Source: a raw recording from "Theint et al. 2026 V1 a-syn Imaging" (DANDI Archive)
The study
Lewy body dementias involve alpha-synuclein aggregates in cortical neurons and impaired visual perception. The authors inject primary visual cortex (V1) of Thy1-jRGECO1a mice with alpha-synuclein pre-formed fibrils, which seed aggregates, or a control solution, and image the awake mice through a cranial window over following months.

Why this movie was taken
It is one of many repeated sessions, at several months and in several mice, of spontaneous or visually evoked activity. This one is 6 months after injection; the file does not say which injection. The head-fixed mouse views gratings drifting in one of 8 directions, 1 s each with 3 s of gray between; onset times and directions are not in the file. Upper layers of V1. jRGECO1a brightens when neurons and their processes fire; it does not report aggregates. Left: fluorescence. Right: rise above each pixel's 30th percentile in this clip, black 0% to white +60%, smoothed; its faint flickering grain is photon noise. 59.6 s excerpt, 150 frames, 0.4 s each (4 raw frames averaged, so brief events are blurred). Pixels 1.1 µm. Frames were rigidly aligned; motion in depth remains, bleaching is uncorrected.

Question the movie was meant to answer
Which neurons or processes in this field change in brightness during grating viewing, when, and how strongly?

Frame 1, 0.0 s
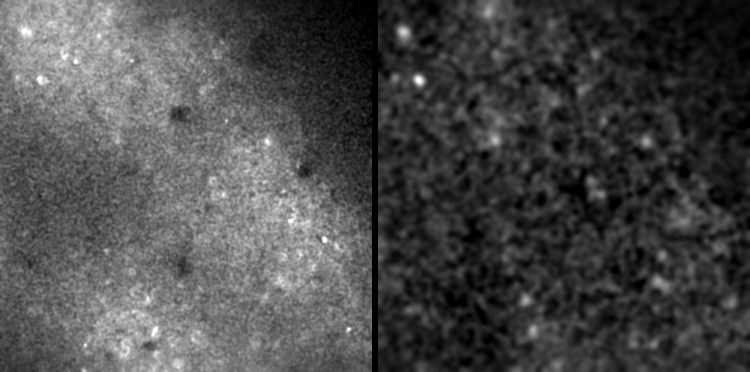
This is upper-layer visual cortex in an awake mouse, a mesh of excitatory cell bodies, dendrites and axons threaded by capillaries. When a neuron spikes, calcium enters through voltage-gated channels and jRGECO1a brightens within tens of milliseconds, then falls by half in about 110-180 ms in Thy1-jRGECO1a lines (PMC6181368). Each 0.4 s frame therefore sums spikes, and a short burst can be gone by the next frame. In healthy V1, many neurons prefer certain drift directions, so successive gratings should recruit partly different subsets. Seeded alpha-synuclein could disturb that recruitment, but this file does not say whether the mouse received fibrils, and one clip cannot show it.

At this moment the neuropil is active, with the tissue about 14% above its own baseline. A few ring-shaped cell bodies, with indicator excluded from the nucleus, lie among it, and the dark round gaps are probably vessels cut across. One small site nears the top of the scale, about +60%, a neighbour is clearly raised, and several others are weaker; they are probably small somata or processes in cross-section. Some bright puncta show no matching rise, so brightness alone does not mean firing; jRGECO1a accumulates in lysosomes in these lines (PMC6181368), which could produce them. Whether a grating is on is unknown.

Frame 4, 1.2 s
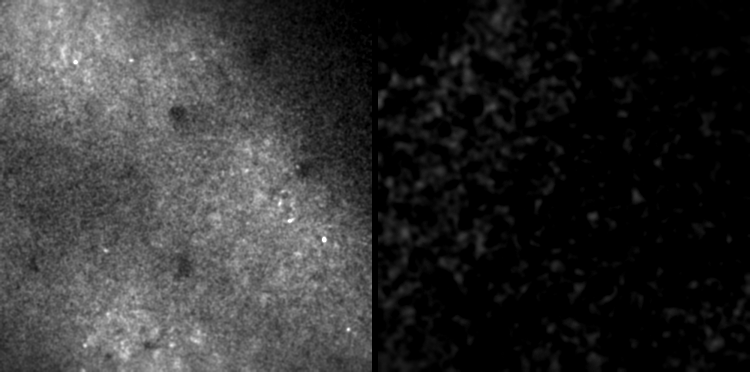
Activity among the small raised sites turns over within about a second, then the shared signal ends at once across the tissue. The brightest site at the start has weakened by 0.4 s, while a close neighbour becomes the stronger of the two. Both stay moderately raised at 0.8 s and are gone by 1.2 s. At 0.8 s a soma in the lower cluster, beside a thin dark capillary, also brightens. Separate neurons firing briefly would give such staggered signals, and a rise that disappears within 0.4 s is compatible with this indicator's fast decay.

Between 0.8 and 1.2 s, the tissue falls from about 13% above its own baseline to baseline, less completely in the upper and left parts. Vessel outlines, steady puncta and fine tissue texture hardly change across that step, so a large movement in depth is unlikely. A sudden loss of shared input to the neuropil, with rapid calcium clearance, is the better explanation. It could mark the end of a grating or of a spontaneous episode; one occurrence cannot decide.

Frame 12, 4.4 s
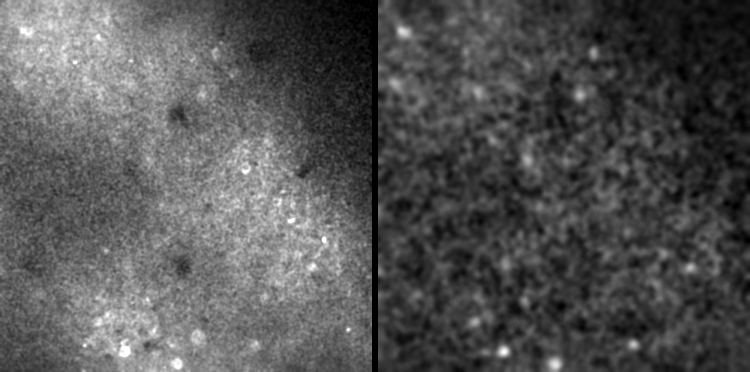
A new, sparse set of neurons becomes active, and by 4.4 s more sites are raised together than at the start. After the dim period continues at 1.6 s, scattered sites light up around the ring-cell group and toward the lower edge at 2.0-2.4 s. Most have faded by 2.8 s as the surrounding neuropil halves, as expected when brief firing and shared input end together.

The later events are stronger. Neuropil climbs steadily from 2.8 s to about 19% above baseline at 4.4 s. At 4.0 s the lower-cluster soma beside the capillary reaches the top of the scale, a second site rises at the left edge of the upper tissue, and a soma beside the upper vessel rises moderately. The lower-cluster soma stays near the top at 4.4 s while others switch on, including a soma about 55 µm away at the lower edge. Staggered onsets against raised neuropil suggest separate cells bursting on shared input. Some round somata are distinct yet not clearly raised, so they are visible but not evidently firing. Whether a grating drove this is unknown.

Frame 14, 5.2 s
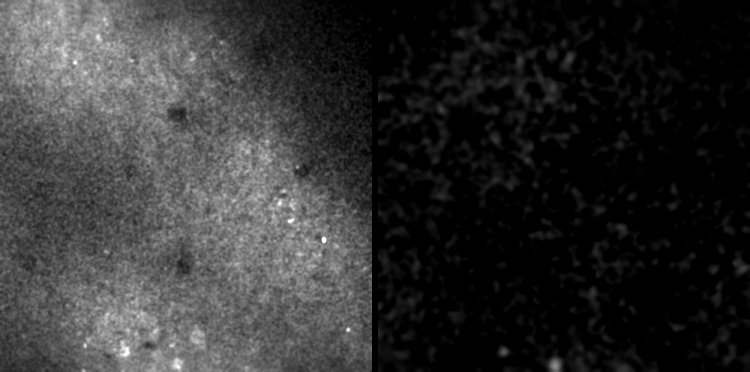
Two lower somata carry the clearest activity while the shared input ends. The lower-edge soma strengthens to the top of the scale at 4.8 s and is still moderately raised at 5.2 s. The lower-cluster soma beside the capillary fades but remains clearly raised at 4.8 s, and has only a small rise left at 5.2 s. Remaining above baseline as the tissue around it dims argues for a real calcium rise in the lower-edge cell, probably a burst of spikes whose tail outlasts the neuropil signal.

Most other sites active at 4.4 s are gone by 4.8 s, while neuropil stays raised, especially in the upper left tissue. Their brief signals fit short bursts and fast indicator decay.

By 5.2 s the whole field falls in one step from about 15% to 2% above baseline, as at 1.2 s and 4 s after it. Vessels, steady puncta and tissue texture stay the same across the step, so the end of shared input explains it better than movement in depth. The 4 s spacing equals the grating cycle, but two falls are too few to assign a response.

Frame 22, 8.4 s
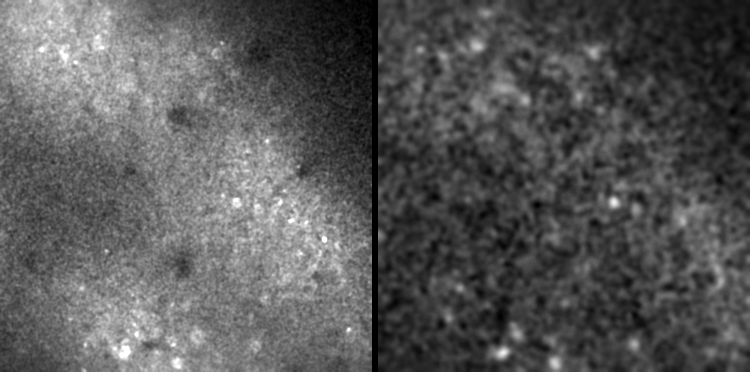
Single neurons first take turns firing during a quiet period, and then the set that was active at 4.0-4.8 s returns. At 5.6 s almost nothing exceeds baseline. One soma-sized site in the upper left tissue is strongly raised at 6.4 s and gone by 6.8 s, which fits a brief burst.

A soma in the lower cluster makes a stronger case. It is unremarkable at 5.6 s, bright at 6.8 s and near the top of the scale at 7.2 s. The same thin dark capillary is visible beside it at every step, so calcium entry during a burst is the better explanation.

At 8.0 s that cell has faded and the signal sits about one cell diameter away, in the soma that was brightest at 4.0 s. The upper-vessel soma rises with it, and by 8.4 s the lower-edge soma has joined while neuropil reaches about 20% above baseline. The same cells returning together after 4 s, the interval between gratings, suggests a visual response, though arousal could also recruit them and grating onsets are not recorded.

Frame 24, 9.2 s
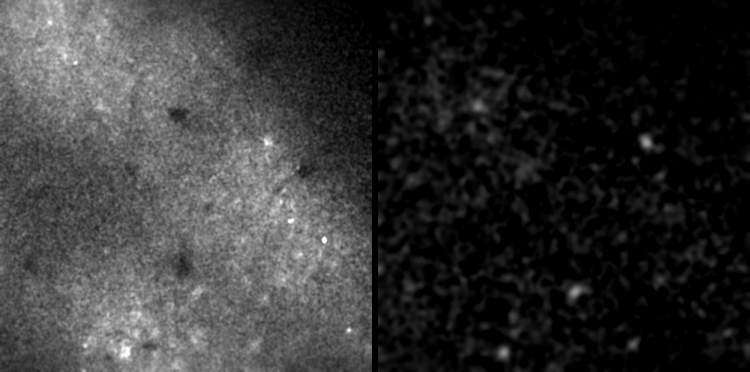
The lower-cluster soma gives the best evidence of firing here, and its timing begins to look stimulus-linked. It is already strongly raised at 8.4 s, reaches the top of the scale at 8.8 s and is still moderately raised at 9.2 s, while the surrounding neuropil falls from about 20% to 12% and then 4% above baseline. The same soma was at or near the top of the scale at 4.0-4.8 s, so it has repeated its burst one grating cycle later. Two occurrences are suggestive, not decisive. A nearby cell brightens by 8.8 s but is lost at 9.2 s, and the upper-vessel soma also stays raised until 8.8 s.

Elsewhere the active set turns over. A central site fades at 8.8 s and disappears. By 9.2 s a site at the edge of the ring-cell group and a crescent-shaped one below it stand out; the crescent, faint at 8.8 s, may be cytoplasm around a nucleus. Tissue texture and vessel outlines are as stable across these steps as at any other time, so these cells probably began firing as the shared input waned.

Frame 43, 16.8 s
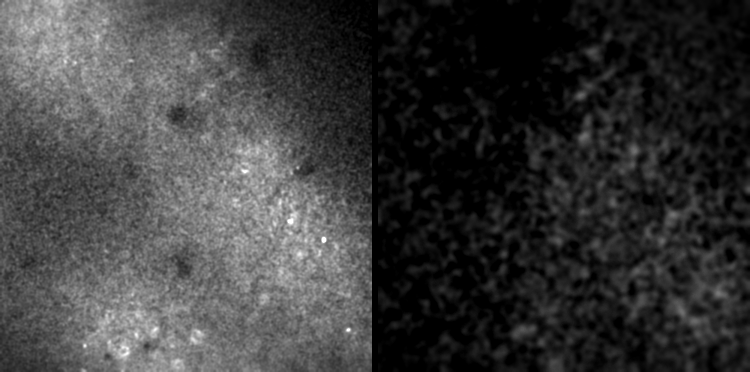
Two patterns now separate: neurons that fire at scattered moments, and a set that returns every 4 s. In the first group, two cells in and beside the lower cluster are near the top of the scale at 10.4 s and neither stands out by 11.6 s. A cell in the ring-cell group is raised at 11.6 s and back near baseline by 12.8 s, which fits a short burst. A very bright source cut off by the field's edge lasts from about 10.0 to 12.0 s and cannot be identified.

In the second group, the lower-cluster soma that peaked at 4.0-4.8 and 8.0-8.8 s rises again at 12.0-12.8 s and at 16.0-16.4 s. The lower-edge soma joins at 12.4 and 16.4 s and the upper-vessel soma at 16.4 s. Neuropil peaks at 12.8 s and falls steeply to its lowest level so far at 13.6 s. Four successive returns at the grating interval, each lasting about a second, make a visual response the most likely cause, although onsets are not recorded and stimulus-linked arousal could contribute.

Between these returns, three sites stand out at 15.6 s, including the 9.2 s site at the ring-cell group's edge. Several ring-shaped somata remain sharp but not clearly raised at 16.8 s.

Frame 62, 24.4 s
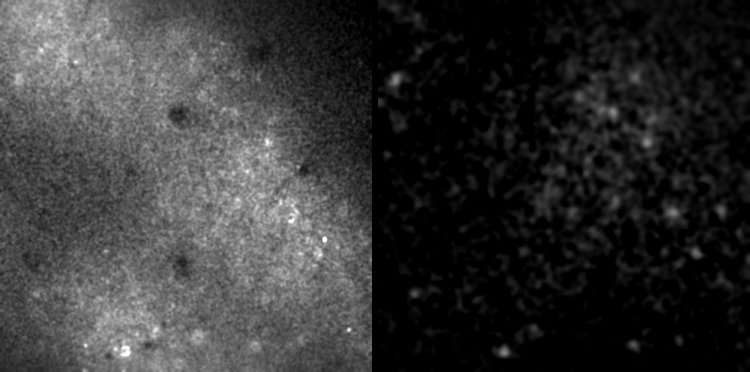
The lower-cluster soma fires in two more cycles. Visible but only weakly raised at 16.8 s, it brightens from 20.0 s, exceeds the top of the scale as a solid bright body at 20.8 s and is largely down by 21.2 s. It is near baseline as a sharp ring at 22.0 s, is strong again at 24.0 s and only moderate at 24.4 s. That makes six successive returns at 4 s, the grating interval, and the unchanged ring and capillary argue against refocusing. The upper-vessel soma rises with it at 20.8 s.

A site at the left edge of the upper left tissue, active at 0.4 and 4.0 s, rises at 20.8-21.2 s and 24.0-24.4 s but not clearly in the cycles between. A neuron preferring some drift directions could behave this way, though directions are not in the file.

Neuropil rises almost everywhere at 20.8 s, to about 15% above baseline, and falls to baseline by 21.6 s, probably as grating-driven input ends. Activity in the ring-cell group and upper right tissue at 23.6-24.4 s is modest. Other cells, including one near the lower edge at 22.8-24.0 s, fire outside the recurring window.

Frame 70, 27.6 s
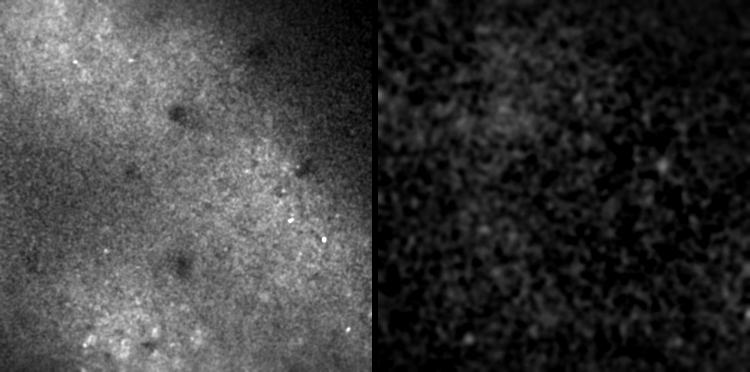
Shared signal drops to one of its quietest levels and then partly returns, and only one soma stands out strongly. The lower-cluster soma loses its rise between 24.4 and 24.8 s while its ring stays visible, a speed that fits jRGECO1a's half-decay of 110-180 ms in these mice (PMC6181368). Almost nothing exceeds baseline from 25.2 to 26.0 s, so the network between recurring responses can be nearly silent.

At 26.4 s neuropil rises over most of the field in one step, to about 8% above baseline, and stays near there to 27.6 s. At 27.2 s a soma at the lower cluster's edge becomes strongly raised, then is only weakly raised at 27.6 s. Neighbouring rings show no comparable rise, which favours a brief burst in that cell. This activity falls outside the times when the 4 s set returns, so it is probably spontaneous or arousal-related rather than driven by grating onset.

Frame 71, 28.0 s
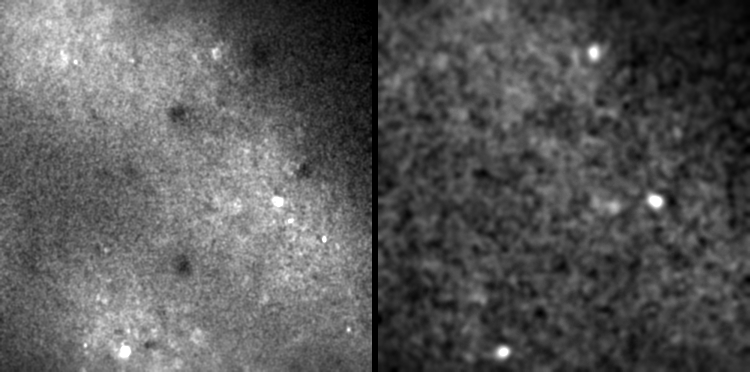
Three widely separated neurons become strongly active within the same 0.4 s step, and two of them are cells that keep returning every 4 s. The lower-cluster soma and the upper-vessel soma go from unremarkable at 27.6 s to the top of the scale, as they did together at 4.0 and 8.0-8.4 s. A third soma, beside steady puncta farther up the tissue, also reaches the top of the scale. A site beside it rises more weakly, and the soma that fired at 27.2 s no longer stands out.

Neuropil jumps in the same step from about 8% to 20% above baseline almost everywhere, while the large vessels, the lower-cluster capillary and steady puncta stay in place. Near-synchronous firing on a shared input therefore explains it better than refocusing. In other mice, V1 neuropil responds to moving gratings more reliably than neighbouring somata (PMC5519560).

This is the seventh return on the grating interval, so a grating response is the best explanation, though onset times are not recorded. In mouse V1, cells with similar tuning are scattered with only weak clustering (PMC4974656), so one grating can recruit such a dispersed set.

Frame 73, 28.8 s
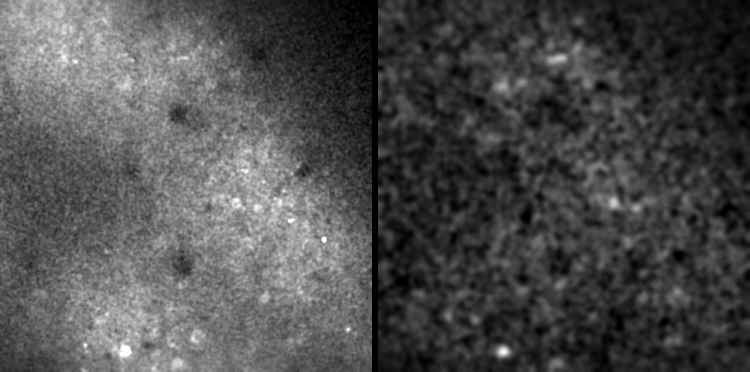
The three neurons that rose together at 28.0 s now part ways, while the shared input continues. The lower-cluster soma stays at the top of the scale through 28.8 s. Because the indicator halves within 110-180 ms (PMC6181368), that plateau means it keeps spiking for about a second, the length of a grating, rather than merely clearing calcium after one burst. The capillary beside it remains visible throughout.

The upper-vessel soma weakens at 28.4 s and hardly stands out by 28.8 s. The soma beside the steady puncta loses most of its rise by 28.4 s, which fits a short burst followed by normal decay. Neurons sharing an onset but not a duration could be driven by the same stimulus with different degrees of adaptation or tuning.

Neuropil eases only slightly, from about 20% to 16% above baseline, so the network stays engaged as individual cells drop out. Sites in the ring-cell group become moderately raised at 28.8 s. A short streak below the upper vessel at 28.4-28.8 s may be a dendrite or movement during line scanning.

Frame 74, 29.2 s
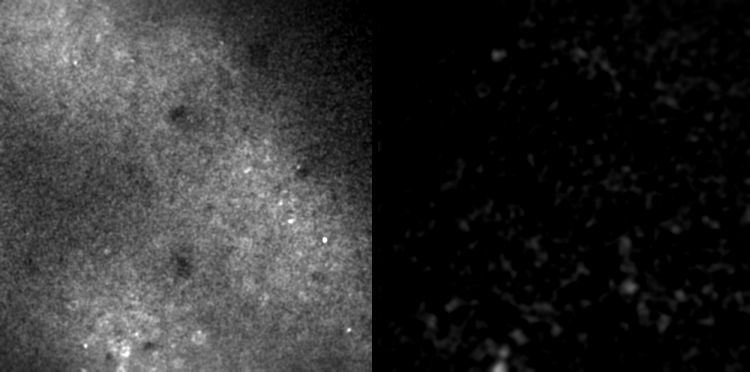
The driven episode ends across the tissue in one 0.4 s step. Neuropil falls from about 16% above baseline to baseline, most completely in the upper and left parts, and two somata in the ring-cell group lose their modest rises. The large vessels and steady puncta stay in place, and fine tissue texture changes no more than between ordinary frames, so loss of shared input is more likely than movement in depth. Similar falls came at 1.2, 5.2, 13.2 and 21.2 s, always about 1.2 s after the recurring set switches on, as expected if they follow the end of each 1 s grating.

The lower-cluster soma changes from a solid bright body to a ring with only a faint rise. The ring shows cytoplasm around a nucleus that excludes the indicator, and the steep loss matches the indicator's fast decay once spiking stops. The field's strongest remaining signal, only moderate, lies about 20 µm away at the lower edge, probably in another neuron that fires as the driven set falls quiet.

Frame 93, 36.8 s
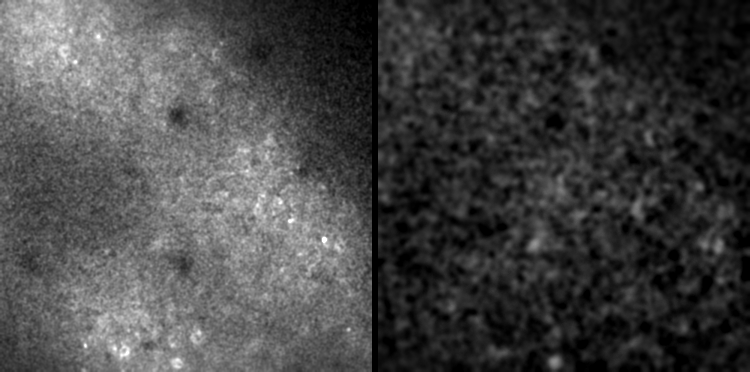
A large joint burst at 34.4 s recruits a different set from the one that returns every 4 s. About seven soma-sized sites are strongly raised together, several at the top of the scale, through the lower cluster, the lower edge and the tissue below and beside the ring-cell group. None stood out like this at 32.8 s; most have faded by 35.2 s, while one lower-cluster cell stays strong through 34.8 s. The capillary and steady puncta remain visible, so near-synchronous firing fits better than refocusing. Neuropil rises mainly in the lower half, suggesting regional shared input.

The burst falls about 2.4 s after the expected onset of the recurring response, when the screen should be gray, so it is probably spontaneous or arousal-related.

The recurring cells themselves respond weakly here. The upper-vessel and lower-cluster somata are moderately raised at 32.8 s, and again at 36.0 and 36.4 s. The lower-edge soma peaks strongly at 36.4 s and is still moderate at 36.8 s, when neuropil is about 12% above baseline almost everywhere. Most sharp rings show no matching rise.

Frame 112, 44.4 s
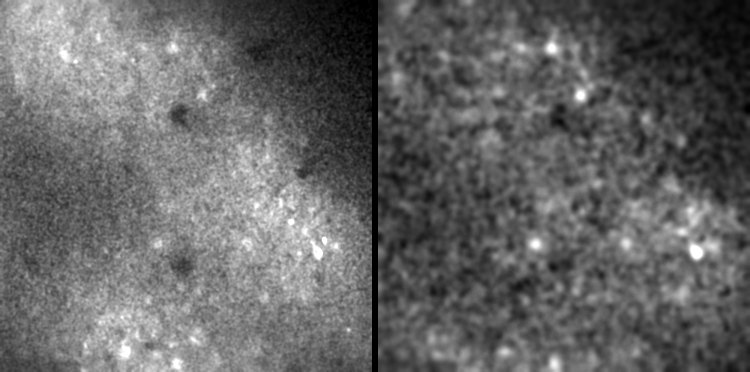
Two groups of neurons alternate here: ring-group cells that fire off the cycle, and the recurring set. At 37.2 s three ring-group cells reach the top of the scale together, with a weaker fourth, as neuropil falls. One beside the steady puncta stays strongly raised until 38.4 s, joined at 37.6 s by a lower-cluster cell, while most tissue is at baseline. All are down by 39.2 s. Repeated spiking in these cells explains so long a rise.

At 40.0-40.8 s the recurring lower-cluster soma climbs to the top of the scale, with the upper-vessel soma and two cells near it, and neuropil rises. At 41.2 s these fade and the cell at the ring group's edge peaks alone.

Neuropil then builds from 42.8 s to about 26% above baseline at 44.4 s, its highest level. Two cells near the upper vessel, one mid-field and an elongated body beside a steady punctum are strongly raised. Highs near 36.8, 40.8 and 44.4 s continue the 4 s rhythm of the gratings. From 43.2 s, however, steady puncta lose about a third of their contrast, so here the imaged depth has probably shifted and part of this last peak may reflect different tissue coming into view.

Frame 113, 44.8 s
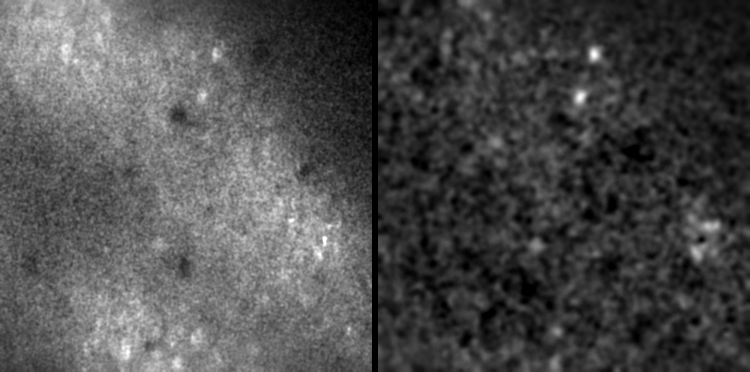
The broad activation at 44.4 s subsides by less than half in one 0.4 s step, and two neurons beside the upper vessel carry the strongest signals. One stays near the top of the scale while the neuropil around it falls from about 26% to 15% above baseline, which requires continued spiking given how fast this indicator decays. Its former active partner disappears. The other is the upper-vessel soma that keeps returning on the 4 s cycle; it rises close to the top of the scale here, later within the cycle than at 28.0 s.

The elongated body by the steady punctum is weaker but still moderately raised beside newly raised patches, and the mid-field soma loses about half its rise. Steady puncta remain unusually faint, as over the previous second, so the imaged plane is probably still displaced and some of these appearances and losses may reflect cells crossing it. The fall in neuropil itself fits shared input ending about a second after it began, as in earlier cycles.

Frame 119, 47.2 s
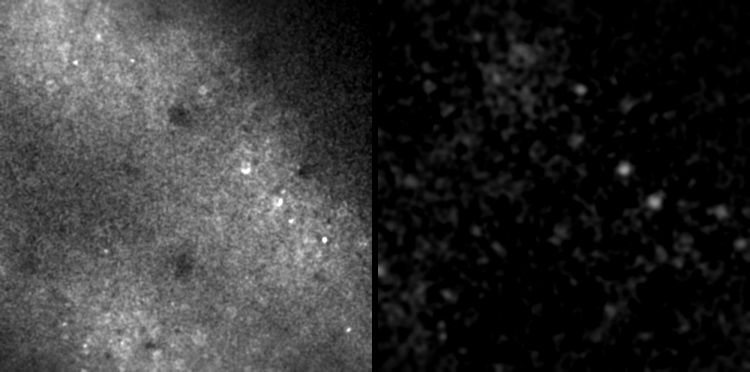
The lower-edge soma fires a second burst within two seconds. Strong at 44.4 s and still moderately raised at 44.8 s, it falls to near its surroundings by 45.2 s, returns to the top of the scale at 46.0 s, then weakens at 46.4 s and is only moderate to faint at 46.8 s. Its body stays visible in between, so renewed spiking fits better than refocusing. The second burst falls about 2 s into the 4 s cycle, when the screen should be gray, together with a broad neuropil rise, so it is probably spontaneous or arousal-linked.

The two upper-vessel somata both lose their rise by 45.2 s. The indicator is fast enough for that, but steady puncta regain their normal contrast in the same step and tissue texture changes more than usual, so the imaged plane probably moves back as well. A weaker site recurs beside that vessel from 45.6 s, in the same cell or a near neighbour.

By 47.2 s two ring-group cells are moderately raised as neuropil falls, one already so at 46.8 s. Puncta sharpen between those frames, so focus may contribute, but the earlier start of one favours firing.

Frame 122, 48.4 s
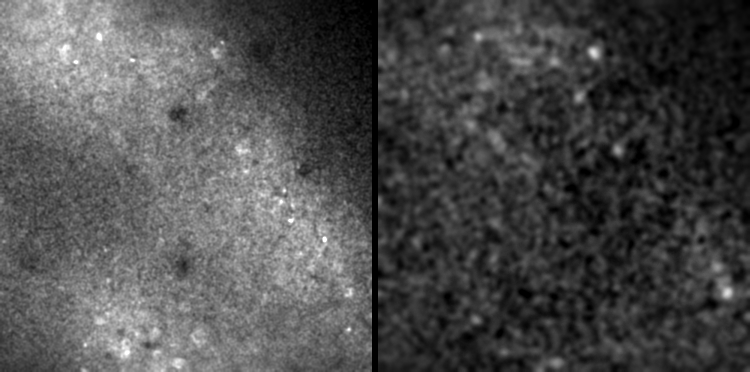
Activity moves from the ring-group cells to the recurring upper-vessel soma as shared signal returns. At 47.6 s one of the two ring-group cells has lost its rise while the other keeps its own, and by 48.0 s that one has faded too, as expected when spiking stops, although its body is also less distinct and focus may contribute.

At 48.0 s the upper-vessel soma becomes strongly raised, and it stays so at 48.4 s. This is the cell that rose at 28.0, 40.0-40.8 and 44.8 s, so it keeps to the 4 s grating interval and is more than a chance burst at the tissue margin. A left-edge soma of the upper tissue rises at 48.0 s and is gone one frame later, compatible with the indicator's fast decay. By 48.4 s a soma near the right edge, a weaker ring-group site and a second upper-vessel cell have joined.

Neuropil rises first in the upper left tissue, then nearly everywhere, to about 16% above baseline. This again falls 4 s after the last driven high, strengthening the case for visual drive; the 46.0 s rise was an additional, off-cycle event.

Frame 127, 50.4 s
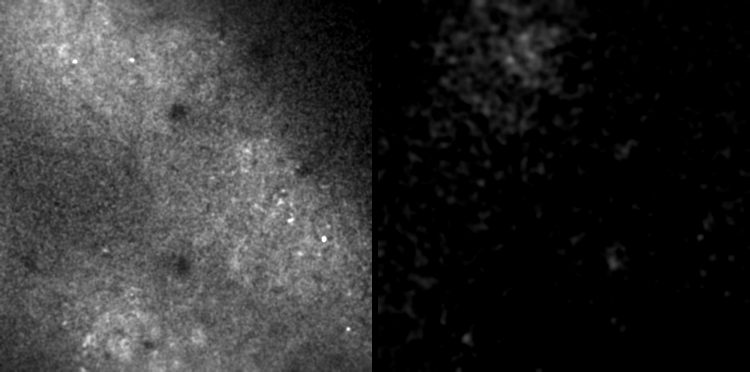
The widest joint recruitment so far comes at 49.2 s, when about fifteen scattered soma-sized sites rise together, from the upper left tissue to the area below the ring-cell group. It comes just as the recurring 1.2 s response should be ending, and mostly in other cells, so it may be a response to grating offset or a spontaneous network burst. Most sites weaken sharply by 49.6 s, as short bursts should with this indicator.

A few cells keep their calcium longer and probably continue spiking. A soma below the ring-cell group stays strongly raised at 49.6 s as neuropil drops from about 15% to 4% above baseline, and a weaker mid-field one lasts to 50.0 s. One near the tissue margin is strong, faint, then moderate again by 50.0 s, probably a second burst, since tissue texture does not change unusually across these steps. The right-edge soma fades gradually.

A ring-group soma peaks only at 48.8 s, and the upper-vessel soma weakens by then, as in earlier cycles. By 50.4 s only upper neuropil remains modestly raised.

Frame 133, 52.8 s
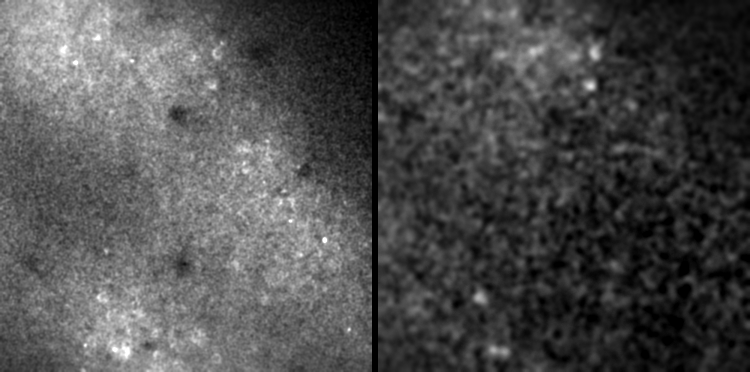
Shared signal rebuilds gradually, and the recurring upper-vessel soma fires again on schedule, followed by a neighbour. That soma is moderately raised at 52.0 s, exceeds the top of the scale at 52.4 s and is still clearly raised at 52.8 s, where its body shows as a crescent. This is its strongest rise, roughly 90% above its baseline, and it again falls 4 s after its last one, matching the grating interval. A cell just below it is moderate at 52.4 s and strong at 52.8 s. The vessel stays visible, so staggered bursts fit.

In the lower cluster, a soma near the capillary peaks at 52.0 s and is lost by 52.4 s, as a brief burst would be with this indicator. The recurring lower-cluster soma is moderately raised at 52.8 s.

Neuropil climbs over about 2.4 s, most in the upper left tissue, to 16% above baseline at 52.8 s. It starts before the recurring response should begin, so growing shared input or arousal probably underlies the early part and visual drive adds to it at 52.0-52.8 s.

